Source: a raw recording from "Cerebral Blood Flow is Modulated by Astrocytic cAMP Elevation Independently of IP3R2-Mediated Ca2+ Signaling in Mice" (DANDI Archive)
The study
The authors ask whether a rise in astrocyte cAMP changes the diameter of brain blood vessels, and whether this needs calcium release through the IP3 receptor type 2 (IP3R2). Mouse cortical astrocytes express bPAC, a bacterial enzyme that makes cAMP under blue light.

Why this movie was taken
It is one of many recordings, made to compare bPAC mice with controls and IP3R2 knockouts; it was not chosen for its content. A 12-week-old female bPAC mouse under ketamine-xylazine was filmed with a one-photon macroscope over somatosensory cortex. The metadata name an Itpr2 (IP3R2 gene) mutant line; the caption does not say whether this animal is a knockout. Albumin-mScarlet labels plasma, so surface vessels are bright. Left: fluorescence. Right: smoothed change from the first 18 s, -5% black to +5% white. Paired bright wall lines mean widening, paired dark lines narrowing, one of each movement. Blue light: 18.9 to 19.9 s; its leak can dim vessels then. The clip covers 0 to 119.2 s of a longer recording, four raw frames averaged per frame (0.8 s). Sideways shifts and broad brightness changes were corrected. Scale not recorded.

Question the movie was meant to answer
Does vessel diameter change after the blue-light pulse, and if so in which vessels, in which direction and when?

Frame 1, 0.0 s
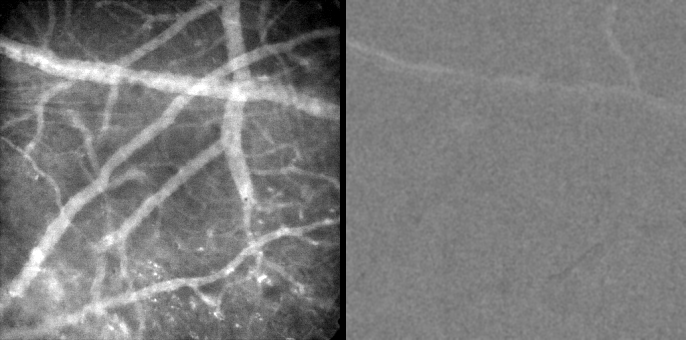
Plasma carrying albumin-mScarlet fills the pial arteries and veins on the surface of the somatosensory cortex, with finer branches feeding or draining the tissue below. Arteries have a wall of contractile smooth muscle, so their tone sets local blood flow; veins have little muscle and mostly follow pressure passively. Diameter and branching suggest candidates for each, but one plasma label cannot settle vessel identity here. Astrocytes, unseen in this channel, wrap penetrating vessels with endfeet and line the brain surface beneath the pial vessels. In other work they release agents that can dilate or constrict vessels, often linked to calcium. The blue pulse at 18.9 s should make bPAC raise astrocyte cAMP; the question is whether vessel muscle then relaxes or contracts, and whether IP3R2 calcium release is needed. This animal's IP3R2 status is unknown.

The vessels are now at pre-stimulus baseline under ketamine-xylazine, which itself alters tone. The change map is nearly flat, and the close-up tissue shows no wall pairs. The broad crossing vessel and a thin vessel joining it are faintly brighter, and a short stretch of the lower vessel carries a faint dark line. Without opposite-wall pairs, these fit plasma-signal fluctuation or slight movement better than diameter change.

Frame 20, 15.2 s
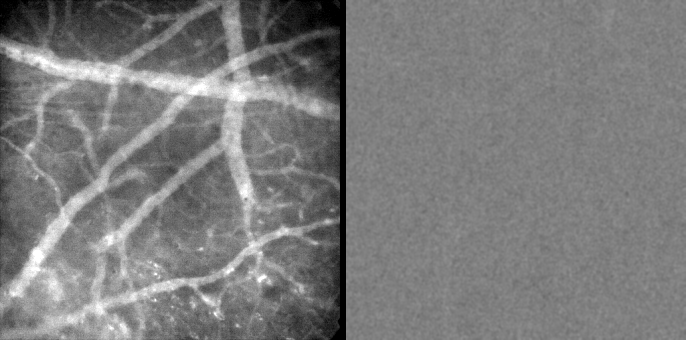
The vessels hold steady baseline tone, but the blood inside some of them varies from second to second. The thin vessel joining the broad crossing vessel is slightly bright at the start, dims by 2.4 s and more strongly at 7.2 to 8.0 s, then swings the other way and is clearly bright at 12.0 s. At 8.0 s its dim stream continues into the broad vessel past the junction, as a single lane toward the field edge. This probably reflects passing blood with more red cells and less labelled plasma, which laminar flow keeps unmixed after a confluence. If so, the broad vessel is a vein and the thin one its tributary; a one-sided wall shift is a weaker alternative.

The broad vessel also dims along much of its length at 8.8 to 9.6 s, more weakly at 10.4 and 12.8 s, and the map is nearly flat again by 15.2 s. No vessel shows lasting paired wall lines, and artery width scatters by only about 1%, so there is no dilation or constriction before the blue pulse. Later single streaks in these vessels should not be read as responses to cAMP.

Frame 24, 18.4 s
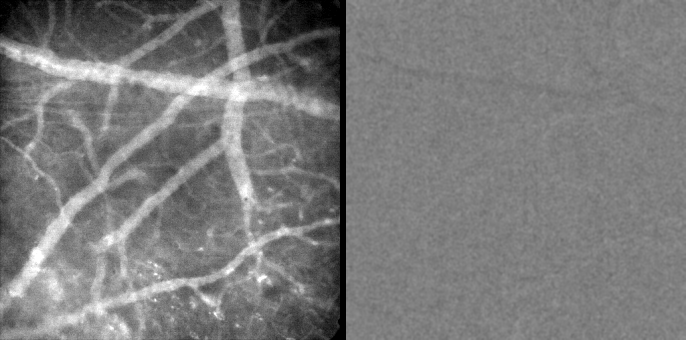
The cortical vessels still hold steady tone on the threshold of the blue pulse, and no vessel shows paired wall lines of dilation or constriction. What varies is again the plasma signal inside the broad vessel and its thin tributary. The tributary brightens faintly at 16.0 and 16.8 s, and its trace reaches the junction. This repeats its brightening at 12.0 s more weakly, as expected if red cell content keeps fluctuating both ways.

At one end of the broad vessel, a bright lane lies beside a dark one at 16.8 s. By 18.4 s a single weak dark streak runs along most of its length, inside the lumen rather than along both walls. Unmixed streams with different plasma fractions probably explain this and support the vein reading; slight sideways movement could also give the bright-dark pair. These changes come and go within a second or two, which sets the flicker that any later response must exceed. They arise too early to be attributed to astrocyte cAMP.

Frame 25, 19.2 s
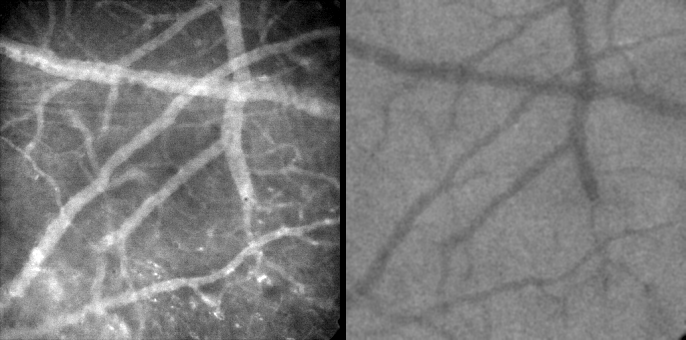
The blue pulse is now reaching the cortex, so astrocytes carrying bPAC have probably begun making cAMP, but no paired wall response can be read under the light's own effect on the image. Nearly every surface vessel, broad or thin, dims at once within a single frame. The dimming fills each lumen from wall to wall instead of marking its two edges, while the tissue between vessels becomes slightly lighter.

Constriction would concentrate the loss along paired walls. It would also be unlikely to strike probable veins and arteries together this fast, because astrocyte cAMP must first act on vessel muscle through slower intermediate steps. A sudden drop in plasma content everywhere is equally implausible, and the baseline flicker was weaker and confined to a few vessels. Leaked blue light, added to the signal and then corrected for overall brightness, explains the pattern best. A small early change in artery width could be hidden in this frame; a real change in tone should outlast the pulse and appear at the walls.

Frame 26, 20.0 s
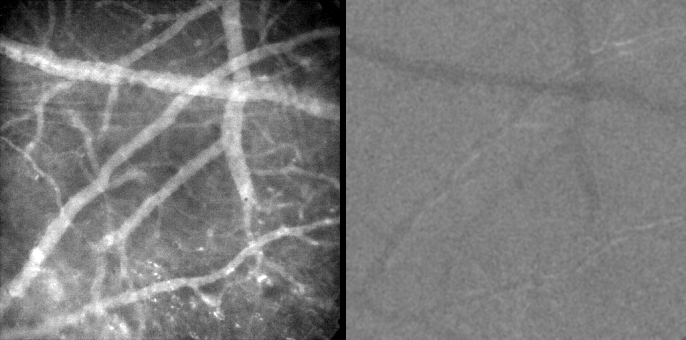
The blue pulse has just ended, and the probable arteries have already begun to widen, about a second after light onset. The wall-to-wall dimming has almost gone from the surface vessels within one frame, which supports the light-leak reading; a real constriction would not reverse everywhere so fast. The broad vessel and the vessel crossing it steeply stay weakly dim inside, from residual leak or changing plasma content.

Faint, patchy bright lines edge the oblique vessel, its continuation beyond the broad vessel, and the lower vessel. These vessels are 3 to 7% wider than before the pulse, against a baseline scatter of about 1%, while the steep vessel and its tributary differ by less than 1%. A gain in width cannot come from simple sideways movement. The widening vessels are probably arteries: the oblique one appears to cross the broad probable vein without joining it, and arterial muscle can relax actively. Astrocyte signals can act this fast: in mice with a light-gated cation channel in astrocytes, flow rose about 0.7 s after light onset (PMC4468581). Blue light alone also dilates surface arterioles but not veins in naive mice, through falling smooth-muscle calcium (PMC5290324), so a direct light effect is not excluded.

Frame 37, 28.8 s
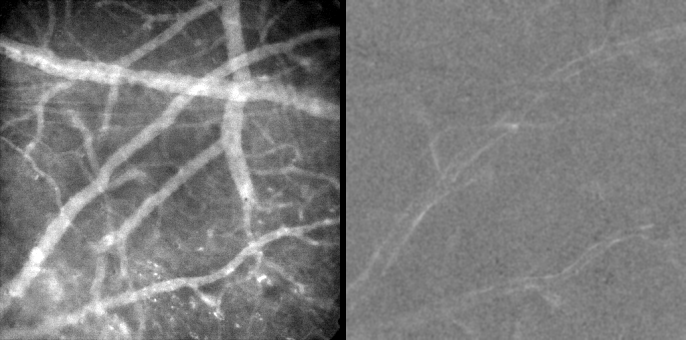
The probable arteries are now dilating in two steps, which confirms the early widening at 20.0 s. The first gain, about 3 to 5%, simply holds until about 24 s while the wall lines stay patchy. From 25.6 s the lines pair along the oblique vessel, and by 28.8 s, about 10 s after light onset, these vessels are 5 to 6% wider, with both walls bright along much of the oblique vessel, its continuation and the lower vessel. Its side branches brighten too. Simple sideways movement would give bright against dark, so smooth muscle is probably relaxing and letting blood pressure push the walls outward.

The broad vessel, the steep vessel and the steep vessel's oblique tributary show no wall pairs, as expected of veins with little muscle. The broad vessel's interior dims and recovers repeatedly, and is nearly flat by 28.8 s; this outlasts the light leak and fits varying plasma content.

A quick step locked to the pulse makes slow drift an unlikely cause of the onset. A fast signal, from astrocytes or from light acting on muscle, could be followed by a slower cAMP-dependent one, but those steps are unseen and nothing here tests IP3R2.

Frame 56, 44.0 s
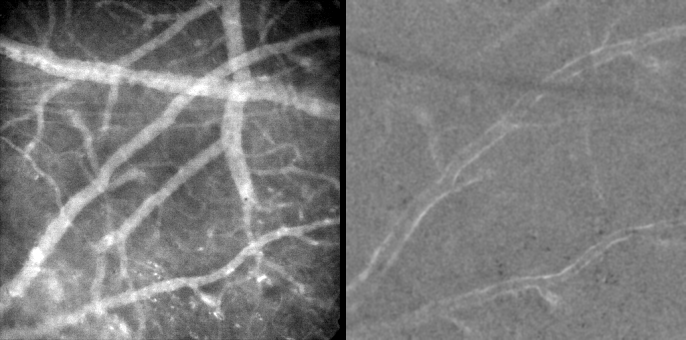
The probable arteries have moved from patchy widening to a sustained, network-wide dilation, about 25 s after light onset. The paired wall lines become more continuous along the oblique vessel, its continuation and the lower vessel until about 39 s, when these vessels are about 9% wider than before the pulse, then mostly hold to 44.0 s. Side branches also stay bright, so the dilation reaches down the arterial tree, perhaps helped by relaxation signals conducted along the vessel wall.

Smooth muscle probably remains relaxed long after the pulse, as lasting astrocyte cAMP or its downstream signals could explain. Vasomotion often cycles in about 10 s, so steady widening without reversal makes it less likely; direct light effects remain possible, and slow anaesthetic drift could add to the later part.

The broad probable vein shows no wall pair. Its interior darkens repeatedly and stays dim from 39.2 s, perhaps because altered inflow changes red cell content. The steep vessel gains one faint wall line, and it and its oblique tributary are now 1 to 2% wider. This is small but above their baseline scatter of about 0.5%, and it follows the arteries, as passive filling of veins would.

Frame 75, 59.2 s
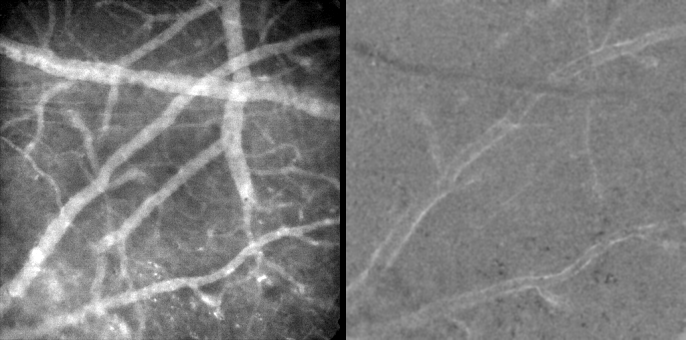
The probable arteries stay dilated about 40 s after light onset, but their tone briefly rises and falls together. The oblique vessel, its continuation and the lower vessel all lose a little width until about 52 s, from roughly 9% to 7% above baseline, then regain it by 55 to 59 s. A dip shared by separate vessels suggests a common influence, such as vasomotion, blood pressure or breathing, rather than the start of recovery. Smooth muscle is probably still relaxed. A response outlasting the one-second pulse this long fits persistent cAMP or downstream signals, with anaesthetic drift as a possible contributor.

The broad probable vein still shows no wall pair. Its dim interior nearly clears at times between 51.2 and 54.4 s and returns, so it fluctuates rather than staying steadily dim, as expected of changing red cell content.

The steep vessel's single wall line becomes more continuous, and its tributary gains a faint line by 59.2 s. Both vessels are now about 2 to 3% wider than before the pulse although clear opposite lines are lacking, so slight passive widening fits better than movement.

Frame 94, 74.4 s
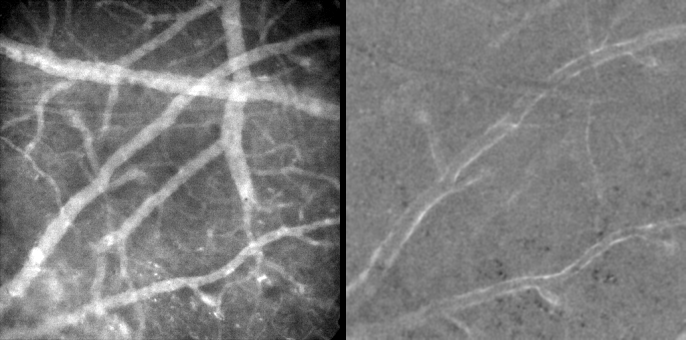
The probable arteries are still dilated 55 s after light onset and have entered a second rise. From about 62 s the oblique vessel, its continuation and the lower vessel widen together, from about 9% to 11 to 13% above baseline by 67 to 74 s, so the dip near 52 s was not the start of recovery. Their wall lines strengthen, and the weak stretch of the oblique vessel and the side branches brighten again.

In frog eggs bPAC activity fell with a time constant of about 10 s after a half-second light pulse (PMC8522238), so the enzyme here has probably fallen far below its peak. Accumulated cAMP or slower downstream signals could keep the muscle relaxed, but a fresh rise this late also suits a slow change in anaesthesia, breathing or blood pressure, which this movie alone cannot exclude.

The broad probable vein still shows no wall pair: its interior is dim to 67 s, nearly clears at 69.6 s, dims again and is weak by 74.4 s, as changing red cell content would produce. The steep vessel keeps a clear line on one wall only, but it and its tributary remain slightly wider, by about 2 to 3%.

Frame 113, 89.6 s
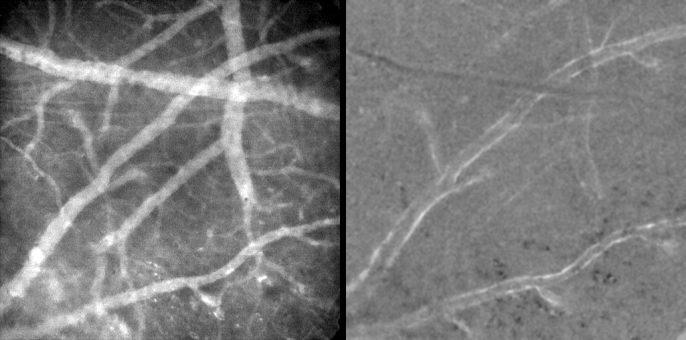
The probable arteries keep widening slowly about 70 s after light onset, from about 12 to 13% above baseline at 74.4 s to about 14 to 16% by 89.6 s, with no sign of recovery. Both walls stay bright along the oblique vessel, its continuation and the lower vessel. Continued relaxation this long after a one-second pulse could reflect lasting cAMP signalling, but slow systemic or anaesthetic drift fits a gradual gain equally well.

A thin vessel meeting the continuation brightens at 78.4 to 79.2 s and again around 84 s. It overlaps the path of the broad vein's thin tributary, whose upper end is bright at 78.4 s and dark at 88.8 s, so much of this is flicker in plasma content and cannot be taken as small-branch dilation.

The steep vessel now offers better evidence of a small venous change. Its long wall line persists, and near its tapered lower end a faint line on the opposite wall becomes clear at 87.2 and 89.6 s. It and its oblique tributary are about 3% wider than before the pulse, perhaps by passive filling from increased inflow. The broad probable vein dims, nearly clears at times around 84.8 to 87.2 s, then dims again without wall pairs, continuing its plasma fluctuations.

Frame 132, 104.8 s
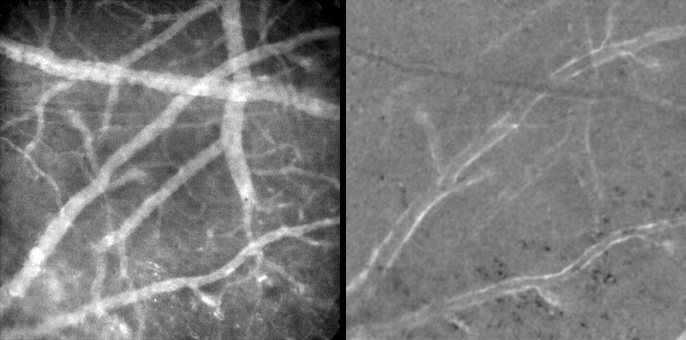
The probable arteries hold their dilation about 86 s after light onset, near 15 to 16% above baseline on average, so their smooth muscle is probably still relaxed. Paired wall lines persist along the oblique vessel, its continuation and the lower vessel; after the rise of the preceding interval, width now wavers by about 1% without a clear trend, and the side branches stay bright. No recovery has begun; lasting cAMP-dependent signals or slow systemic and anaesthetic drift could each sustain this.

The probable veins of the steep territory now show firmer signs of slight widening. The steep vessel's main wall line persists and can be traced faintly above the broad vessel, where that stretch has widened too. Opposite it, the short lower line recurs, and another faint line near the junction curves into the oblique tributary, which now carries faint lines on both walls. Steep vessel and tributary are each about 4% wider, well above their baseline scatter of about 0.5%, and simple movement would darken one wall. Passive distension by increased inflow is plausible.

The broad probable vein has no wall pair. Its interior darkens most around 102.4 s, then narrows to a weaker dark lane, as changing red cell content would produce.

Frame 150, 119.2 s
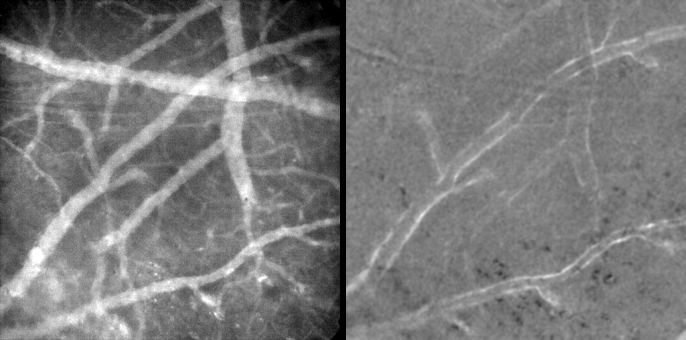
The probable arteries end the clip at their widest, about 100 s after light onset: roughly 15% above baseline for the oblique vessel and 18% for its continuation and the lower vessel. A further small gain after about 110 s shows that their smooth muscle has not begun to regain baseline tone. Both walls stay bright, with side branches included and no lasting fading.

The steep probable vein and its oblique tributary now give their clearest evidence of slight widening, about 4 to 5%. The lower line opposite the steep vessel's main wall line lengthens from about 112 s, another runs above the junction by 119.2 s, and the tributary has moved outward on both walls. Passive distension by greater arterial inflow would explain a change that is weaker and later than the arterial one. The broad vein still only flickers inside, and is nearly clear by 119.2 s except at one end.

Arterial dilation that begins within about a second or two of the pulse fits a light-triggered cause, which could be astrocyte cAMP or light acting on muscle. The slow growth since about 60 s is less tied to the pulse and may include anaesthetic drift. With the genotype unknown, the need for IP3R2 remains unresolved.

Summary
Pial arteries set cortical blood flow through the tone of their smooth muscle, and nearby astrocytes may adjust that tone; veins mostly follow pressure. Vessel identities here are inferred from branching and behaviour. Until 18.4 s no vessel changed diameter beyond a scatter of about 1%; plasma content flickered, mainly in the broad probable vein and its thin tributary. At 19.2 s blue light reached bPAC in astrocytes, presumably starting cAMP production, while all lumens dimmed together, best explained by light leak. By 20.0 s the probable arteries were already wider, a 3 to 5% step that held to about 24 s. They widened again from 25.6 s to about 9% by 39 s, dipped together to about 7% near 52 s, then rose from about 62 s to roughly 15 to 18% by 119.2 s without recovery, so muscle probably stayed relaxed. The steep probable vein and its oblique tributary widened later and less, by 1 to 2% near 40 s and 4 to 5% at the end, perhaps through passive filling.

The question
Yes, diameter changes after the pulse: the probable arteries widen within one to two seconds of light onset, keep widening in stages and are widest at the end. The steep probable vein and its tributary widen slightly and late; the broad vein shows no clear wall change, and no measured vessel lastingly constricts. Direction, timing and relative size are clear; vessel type is only partly settled. The abrupt onset makes drift an unlikely trigger, but the slow rise after 60 s may include drift in anaesthesia or breathing. Astrocyte cAMP is not proven as the cause. Blue light alone dilates arterioles but not veins in naive mice (PMC5290324), and awake control mice also dilated to cortical blue light, possibly through seeing it (PMC10487464). In one control recording of this dataset, three measured vessels showed no early step and changed by less than 2%, but they may not be arteries. A second recording under this subject id shows no comparable early step and only small later changes, so the response is not uniform. With the genotype unknown, the movie says nothing about IP3R2.

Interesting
First, dim or bright lanes pass from the thin tributary into the broad vessel and stay unmixed (8.0 s, for example), later continuing as interior flicker. Varying red cell content is likely, with moderate confidence. Labelling red cells and imaging faster would test this and confirm flow direction.

Second, dilation has distinct phases: a fast step, a slower rise, a brief dip shared by all the arteries, and a long second rise. A fast light or astrocyte signal followed by slower cAMP effects and systemic drift could produce this; confidence in the phases is good, in their causes low. Repeated pulses and no-light recordings with blood pressure and carbon dioxide monitoring would separate them.

Third, the steep vein and its tributary widen after the arteries, but the broad vein does not. Increased inflow may distend one drainage territory more than another; confidence is moderate for the widening and low for the cause. Line scans of diameter and flow in both veins, with artery labelling, would test it.

Fourth, dark specks appear in the tissue near the lower vessel, faintly from about 28.8 s and more clearly later. They lie on bright puncta and fade gradually, and similar specks appear in the control recording, so bleaching of labelled or autofluorescent cells, perhaps macrophages that took up albumin, is more likely than tissue pushed by the dilating artery. Two-photon stacks with a macrophage marker, and recordings without blue light, would test this.

